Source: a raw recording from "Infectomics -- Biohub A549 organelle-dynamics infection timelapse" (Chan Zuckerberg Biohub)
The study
Live A549 human lung adenocarcinoma cells carrying fluorescent reporters are imaged in 3D over time on Mantis, a label-free and light-sheet microscope, uninfected or infected with Zika or Dengue virus. For this marker set the listed conditions are uninfected (9 fields, well B1) and Dengue virus, MOI 5 (9 fields, well B2).

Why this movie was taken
It is one uninfected control field (no virus or vehicle added) in a survey collection and was not chosen for what it shows. Top panel: light-sheet fluorescence, green = H2B (nucleus), magenta = CAAX (plasma membrane). Bottom panel: label-free phase of the same field, one plane. No channel reports infection. 0.182 µm per pixel; 44 frames, 28.1 min apart, from 4 h to 24.13 h after the other wells were infected (taking the archive's 'hours post perturbation' as the first frame). The fluorescence is a projection that may not span the full cell depth, at gamma 0.7 with fixed contrast; the brightest parts can saturate. Bleaching, drift and focus are uncorrected. Fields of one well may overlap, so they are not independent replicates.

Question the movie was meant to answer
How do the nuclei, plasma membranes and overall form of uninfected A549 cells behave over about 20 h, as a reference for infected wells?

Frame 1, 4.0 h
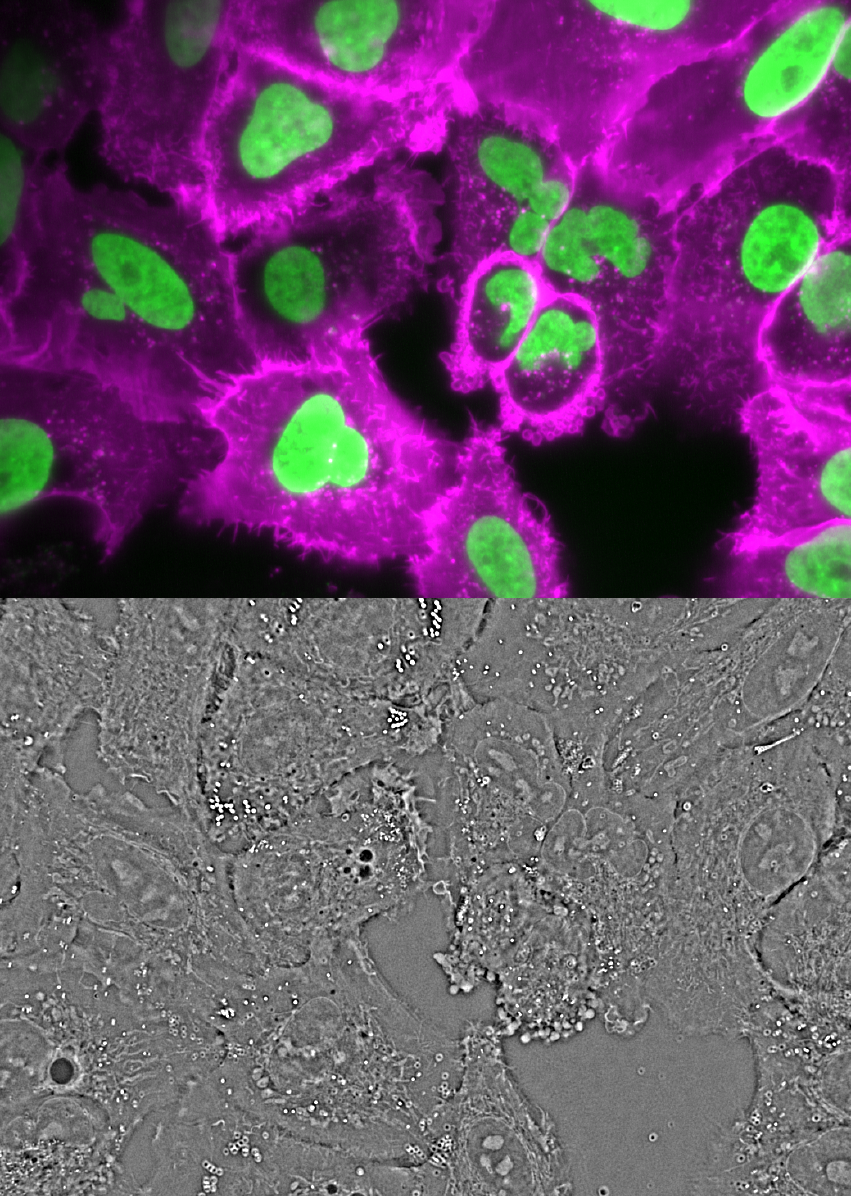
These are A549 cells, a lung adenocarcinoma line with an alveolar type II-like character, growing as an incomplete, uninfected epithelial sheet. H2B is built into nucleosomes, so it reports chromatin and nuclear form. The prenylated CAAX tag inserts into the inner leaflet of the plasma membrane and also marks some internal vesicles. Over about 20 h the cells should spread, migrate, crowd and divide, giving the baseline against which Dengue-induced changes can be judged.

Most cells are in interphase, flat and adherent, with smooth-edged chromatin and, in phase, visible nucleoli and many granules or droplets. Cells bordering the open substrate extend fine membrane spikes, and one carries a broad, ruffle-like edge, so the sheet has motile margins. Phase also shows nucleated cells with almost no CAAX signal, so a membrane-dark area is not necessarily empty.

Two adjoining compact cells have crescent-shaped nuclei and clustered blebs on their free edges. They are probably daughters of a recent division, re-forming nuclei and starting to respread, though stress could also cause blebbing; later respreading would favour division. Several nuclei are already lobed, and one carries a small side lobe joined to it by a narrow neck. Such irregularity is common in aneuploid cancer lines, so here it cannot be read as viral damage. H2B intensity varies widely, probably reflecting mostly reporter expression.

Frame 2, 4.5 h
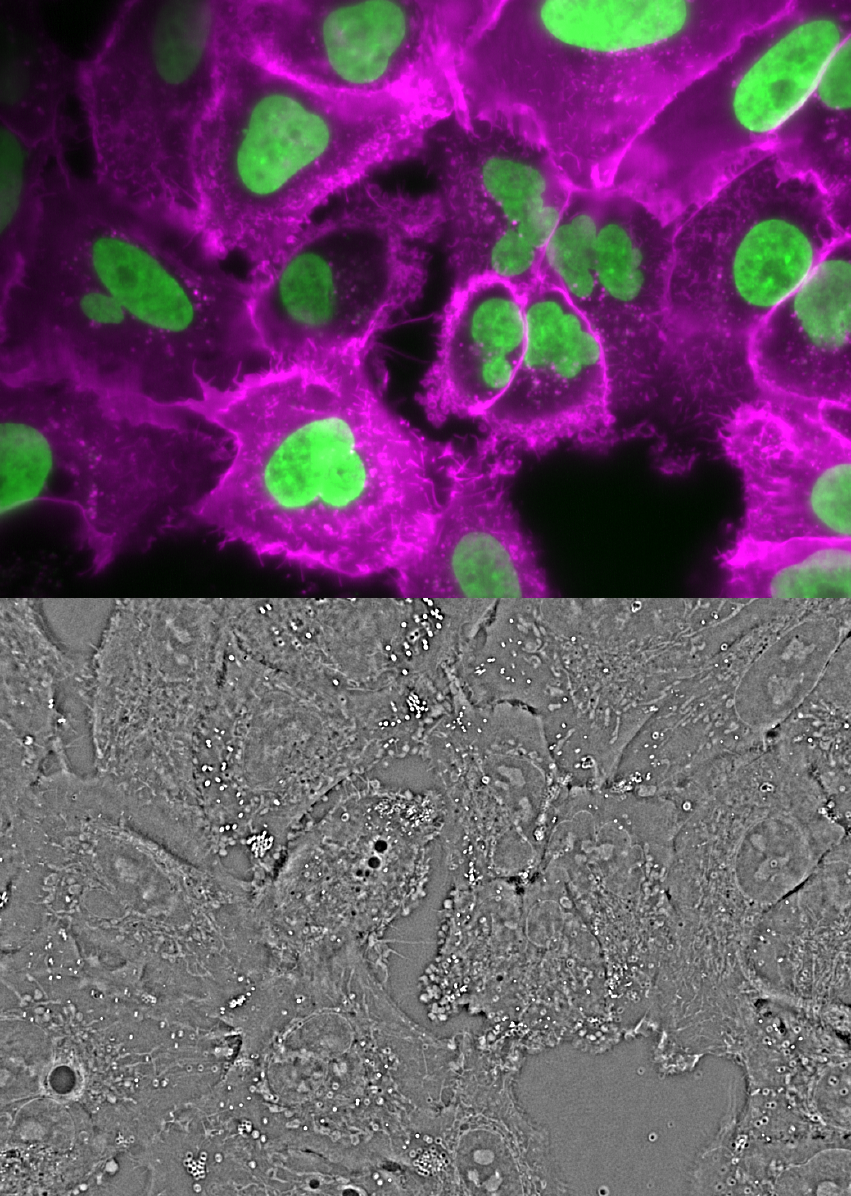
The two compact cells are re-forming interphase-like nuclei and beginning to flatten, which favours the earlier reading that they are daughters of a recent division. One crescent of chromatin has filled out into a rounded nucleus with a small attached lobe, and its sister's has broadened into a multilobed one. This fits chromatin decondensing as nuclear import swells the new nuclei. The bright membrane rims have thinned in places and the cells cover slightly more area, but their free edges still bleb, so cortical contractility probably remains high.

The cell across the gap has done the opposite: its broad ruffled front has withdrawn, gaps have opened along its border with the neighbour above, and its body has become more compact. Thin membrane strands now cross the gap toward the daughters, probably retraction fibres or tethers. This could be ordinary protrusion–retraction cycling or early mitotic rounding, but its chromatin shows no condensation. Nearby lobed nuclei also change outline, suggesting that they are deformable in these uninfected cells.

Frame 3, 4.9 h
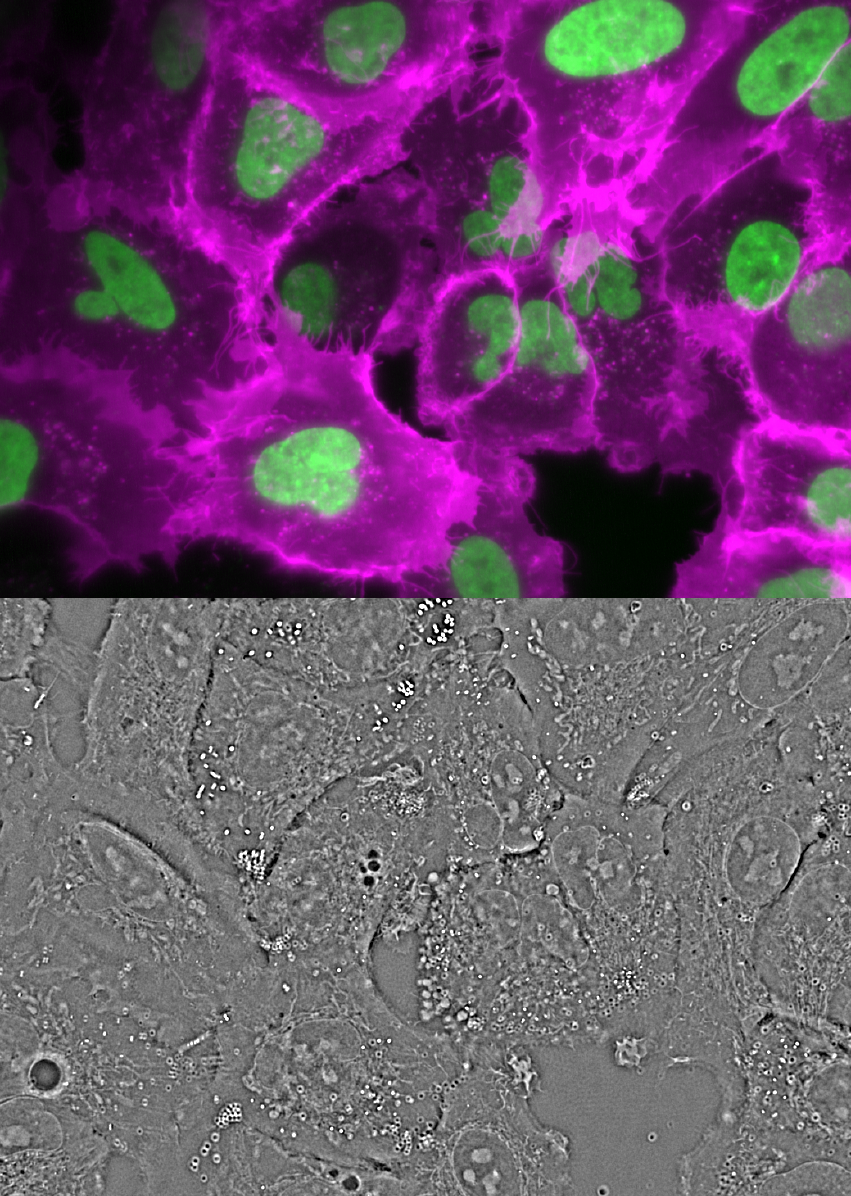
The sheet is mainly remodelling its edges. The bright-CAAX cell above the lobed nuclei now has a perforated membrane sheet and fine fibres lying across two neighbours' nuclei, where before it met them at a narrow border. Probably it pushed a ruffling lamella over or under them; the trailing fibres could instead be left by a partial retraction. The projection cannot tell which membrane is on top.

The cell with the bilobed nucleus has spread a broad, smoother lamella toward the compact pair, narrowing the gap, and the strands that crossed it are gone. The previously compacted cell has also re-expanded, largely closing the opening above it, with uncondensed chromatin. This favours protrusion–retraction cycling over mitotic rounding.

The compact pair shows fewer fluorescent blebs and a broader lower edge, consistent with respreading, though phase still shows bleb-like bodies along one side. One nucleus is deeply indented again, so nuclear outline is not a simple guide to how far the nuclei have re-formed; the indentation may be persistent lobing or cytoskeletal deformation.

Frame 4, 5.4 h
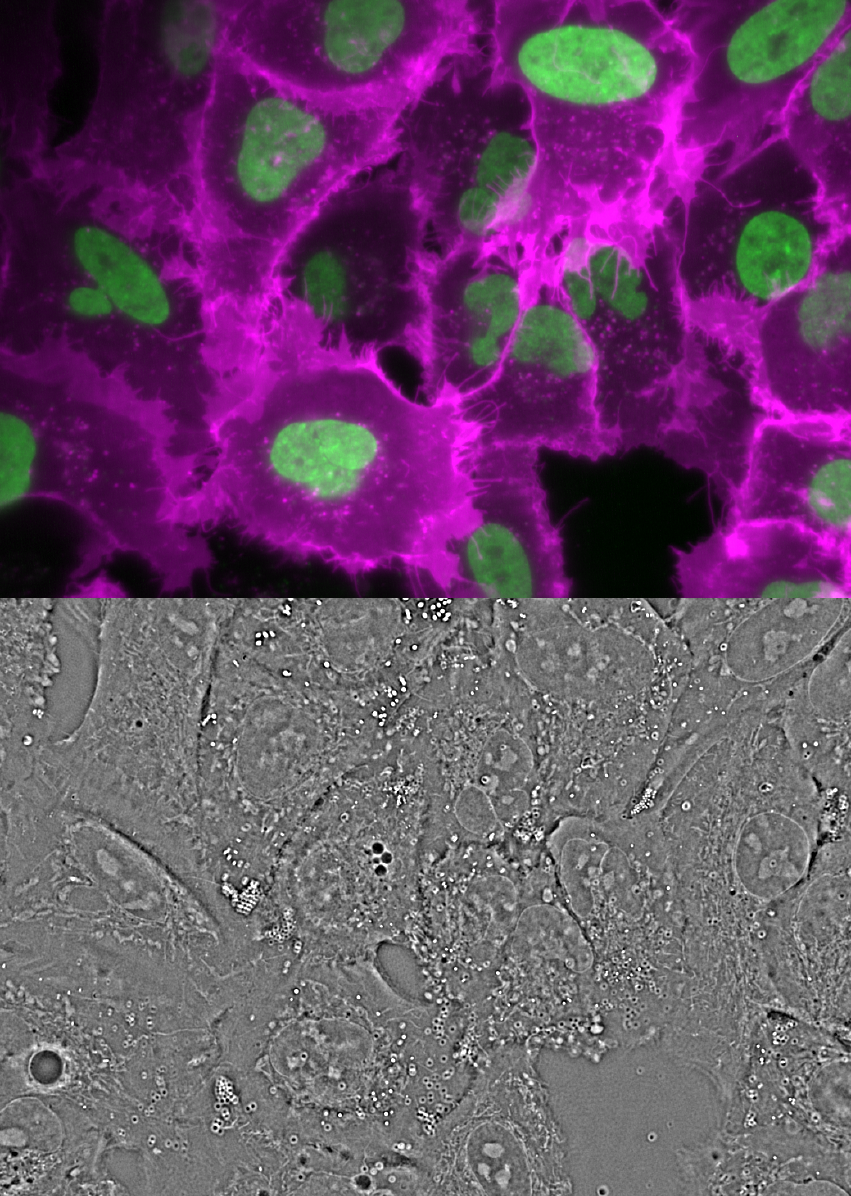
The compact pair is completing its respreading and rejoining the sheet. The left cell's bright ruffled CAAX rim has opened into a broader border against its neighbour, and most of the bleb-like bodies along its edge in phase are gone, so cortical contractility has probably eased as adhesion takes over. Their nuclei have grown in projected area from about 84 and 112 µm² at 4.0 h to about 120 and 140 µm², as expected if import is still swelling post-mitotic nuclei, although flattening of the cells could contribute. The left nucleus remains deeply indented, so indentation can outlast the compact stage.

The bright-CAAX cell's nucleus has shifted toward its front, which still overlies the lobed nuclei and now reaches the pair's border. Nuclear movement behind the front favours forward migration over my alternative of fibres left by retraction.

Spreading by the cells around the gap beside the pair has shrunk it to a small hole. The bilobed nucleus there has a shallower cleft, perhaps because cytoskeletal forces have reshaped it or the nucleus has turned.

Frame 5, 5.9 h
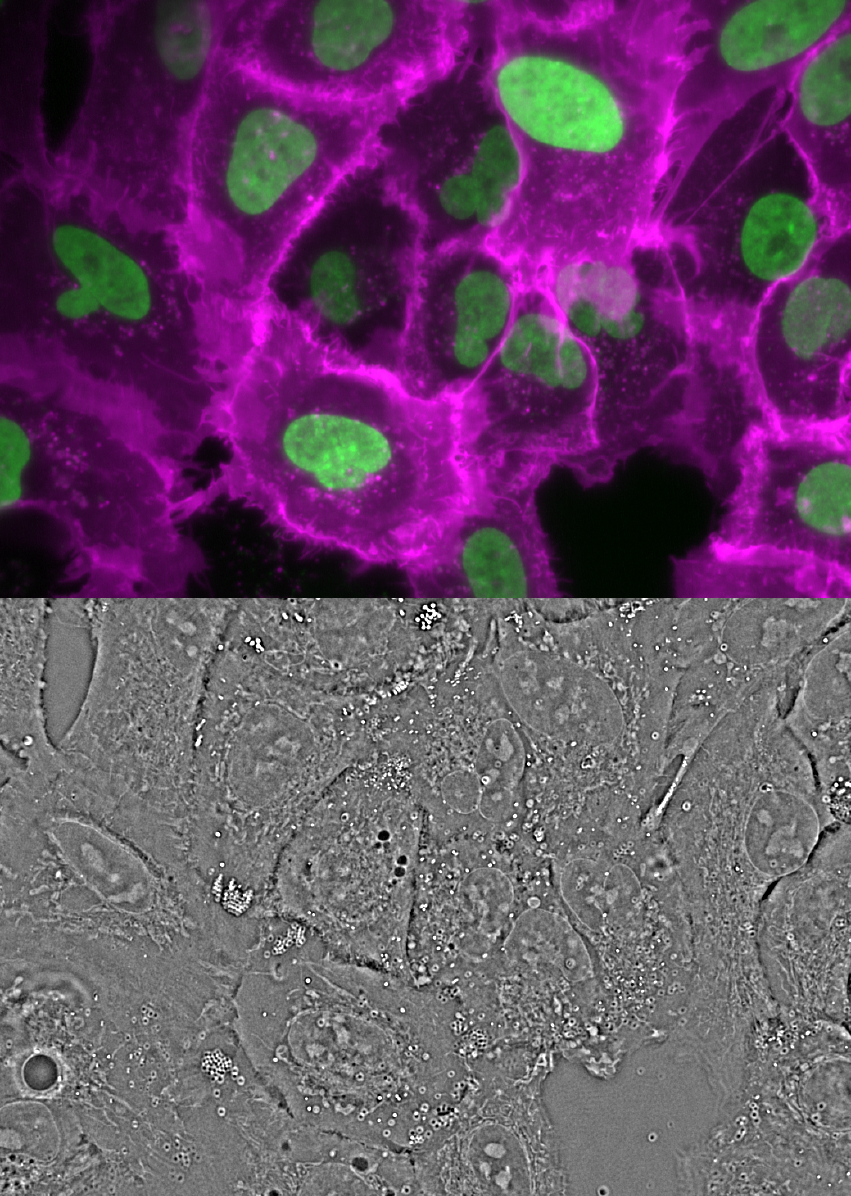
The bright-CAAX cell is advancing over its neighbours. Its nucleus has moved about 9 µm toward the front in half an hour, and the perforated, fibre-tipped membrane there has become a more continuous sheet covering much of a neighbour's lobed nucleus in projection. This strengthens the migration reading: probably ruffles and spikes have consolidated into a lamella. Along its flank, long strands now reach back toward the upper neighbour, with a tapered, refractile process in phase, as expected if adhesions there are releasing, though they could be tethers between cells.

The cell with the bright bilobed nucleus and its neighbours have closed the last small hole. Along that cell's opposite side the CAAX-labelled membrane has drawn back, but phase shows granules and thread-like organelles in the dark area, so a thin, CAAX-dim cell probably lies there rather than bare substrate.

The small side lobe seen at 4.0 h is still joined to its nucleus, although overlap could mimic a connection. Another indented nucleus, in the former compact pair near the advancing front, has become smoother, again suggesting reversible deformation.

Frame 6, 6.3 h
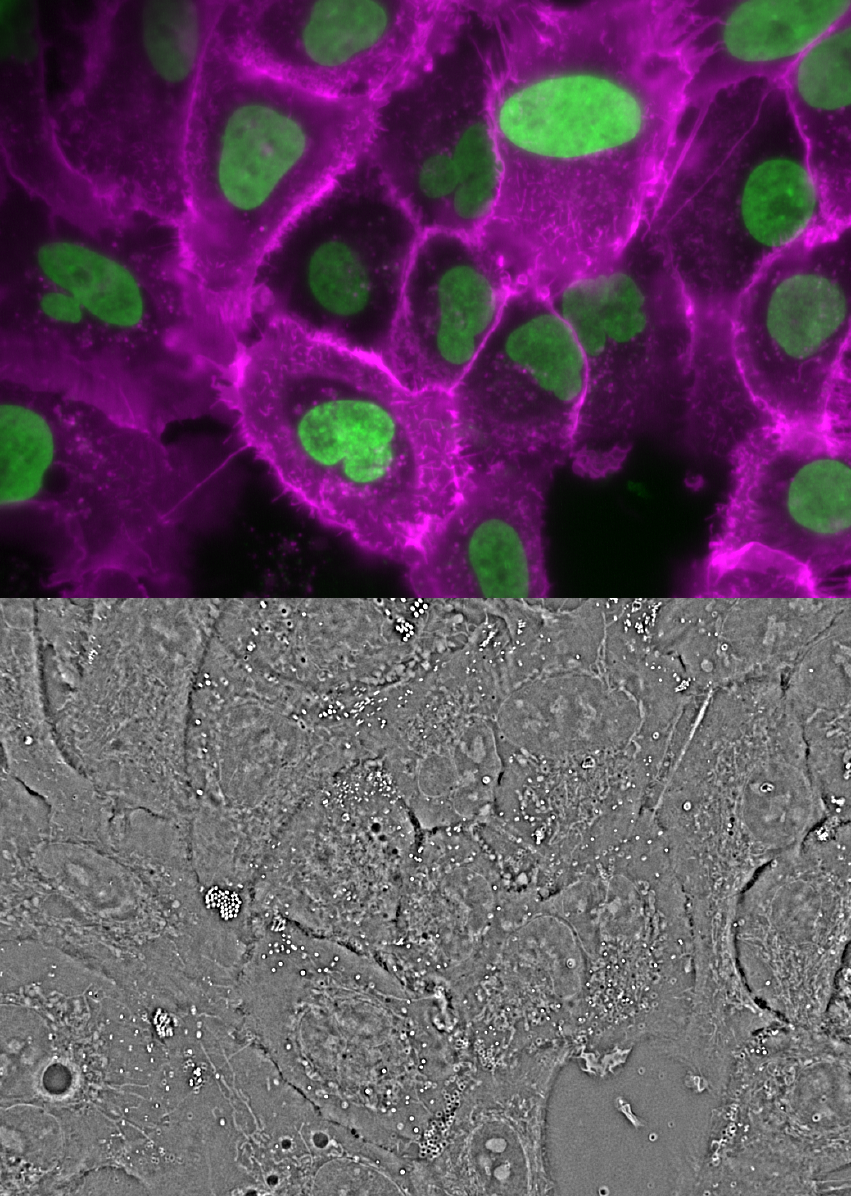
The bright-CAAX cell has stopped advancing and pulled back its overlapping front. Its membrane no longer veils most of the neighbour's lobed nucleus, and small CAAX-rich rings and blebs remain at the new border, probably membrane left by the retracting ruffle. Its nucleus has shifted only about 3 µm while turning by roughly 30°, and its flank process has thinned into a straight strand, as if stretched under tension. The overlap was therefore brief, more like probing over neighbours, although the cell body has kept the ground it gained.

Where the overlap has cleared, neighbouring cells meet along cleaner, narrower CAAX borders. One nucleus there has lost much of its indentation, which supports reversible deformation or turning of lobed nuclei. The bright bilobed nucleus has regained a deep cleft, and its chromatin looks coarser than half an hour ago. That may be early condensation in prophase, though its outline is intact and texture alone cannot settle it.

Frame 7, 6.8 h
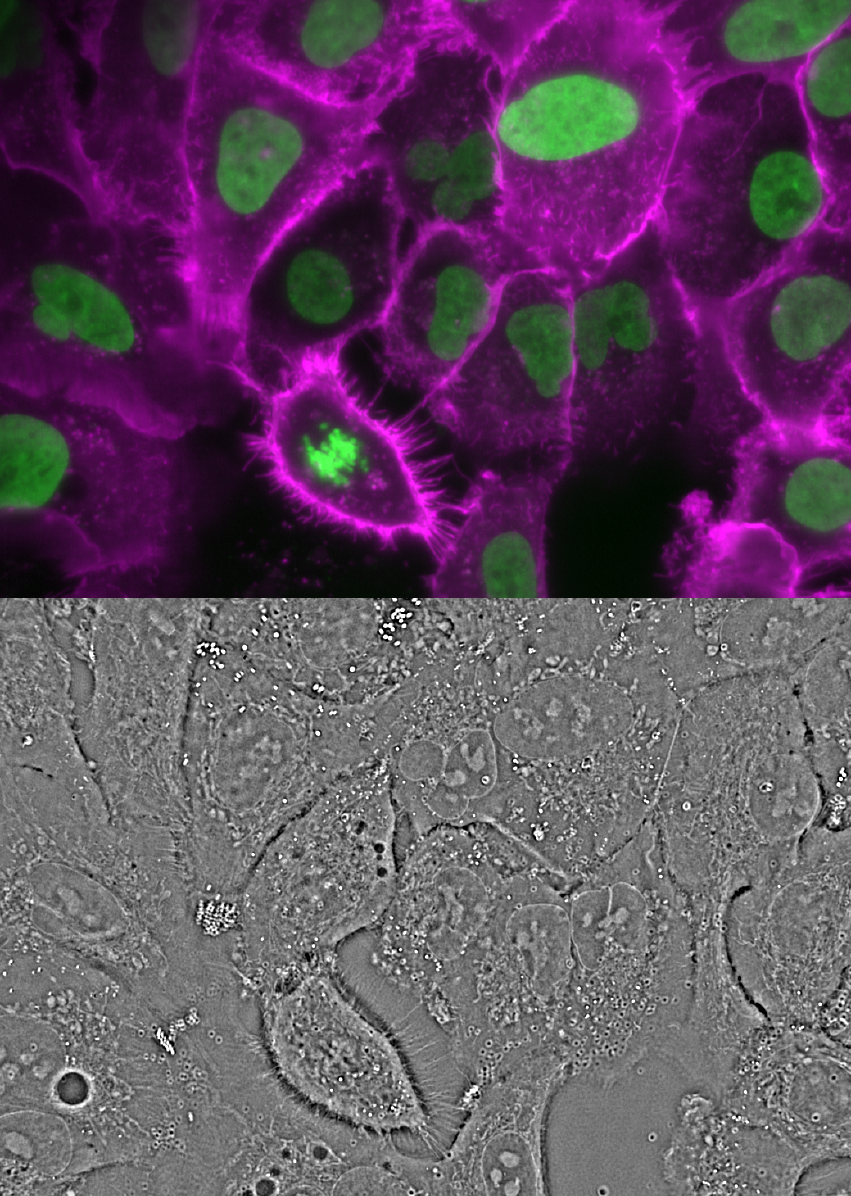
The cell with the bright bilobed nucleus has entered mitosis, the first clear entry in this field. Its coarse chromatin has become a dense, ragged mass with a few pieces outside it, and phase no longer shows a nuclear outline or nucleoli. This fits prometaphase: condensed chromosomes, a probably dismantled envelope, and spindle microtubules gathering chromosomes towards a plate not yet formed.

The cell has narrowed into a spindle shape with a strong CAAX rim, probably as cortical tension rises and adhesions are dismantled. Its withdrawal has opened bare substrate towards its neighbours, crossed by dense retraction fibres that keep it anchored; it still touches a neighbour at its upper end. Work in other cells credits such fibres with helping to orient the spindle, although a cortex-intrinsic cue may also do this [PMC7521479].

The bright-CAAX cell's front has meanwhile tidied into a sharper border, with its long flank strand gone, as expected after retraction.

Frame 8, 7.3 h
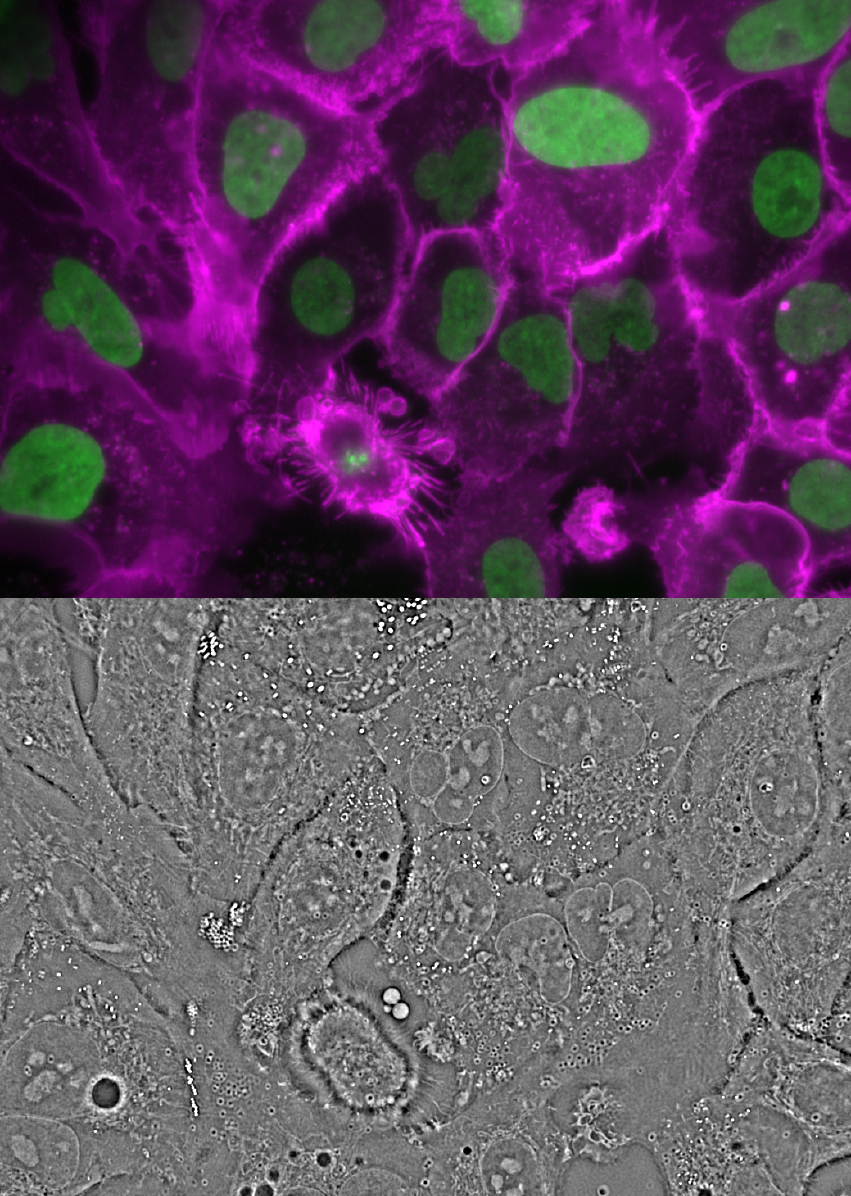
The mitotic cell has rounded up. In phase it has shrunk from a spindle shape to a compact, thick-edged oval, as expected when a contractile cortex and rising internal pressure lift the body while dense retraction fibres keep it anchored. Clusters of rounded CAAX blebs now ring it, probably where the membrane bulges from the tensed cortex. Only a small, blurred patch of H2B remains; most chromosomes have probably risen above the imaged depth, so this is not evidence of chromatin loss, and metaphase cannot be told from anaphase. Death during mitosis could also cause blebbing; two daughters would argue against it.

Neighbours are spreading into the bare area below the former compact pair, which phase shows much reduced. A ruffled, CAAX-rich body without visible chromatin now sits there, perhaps a ruffle or membrane fragment from the cell whose ruffled edge faced that space. Interphase nuclei elsewhere keep their forms, including the lobed ones.

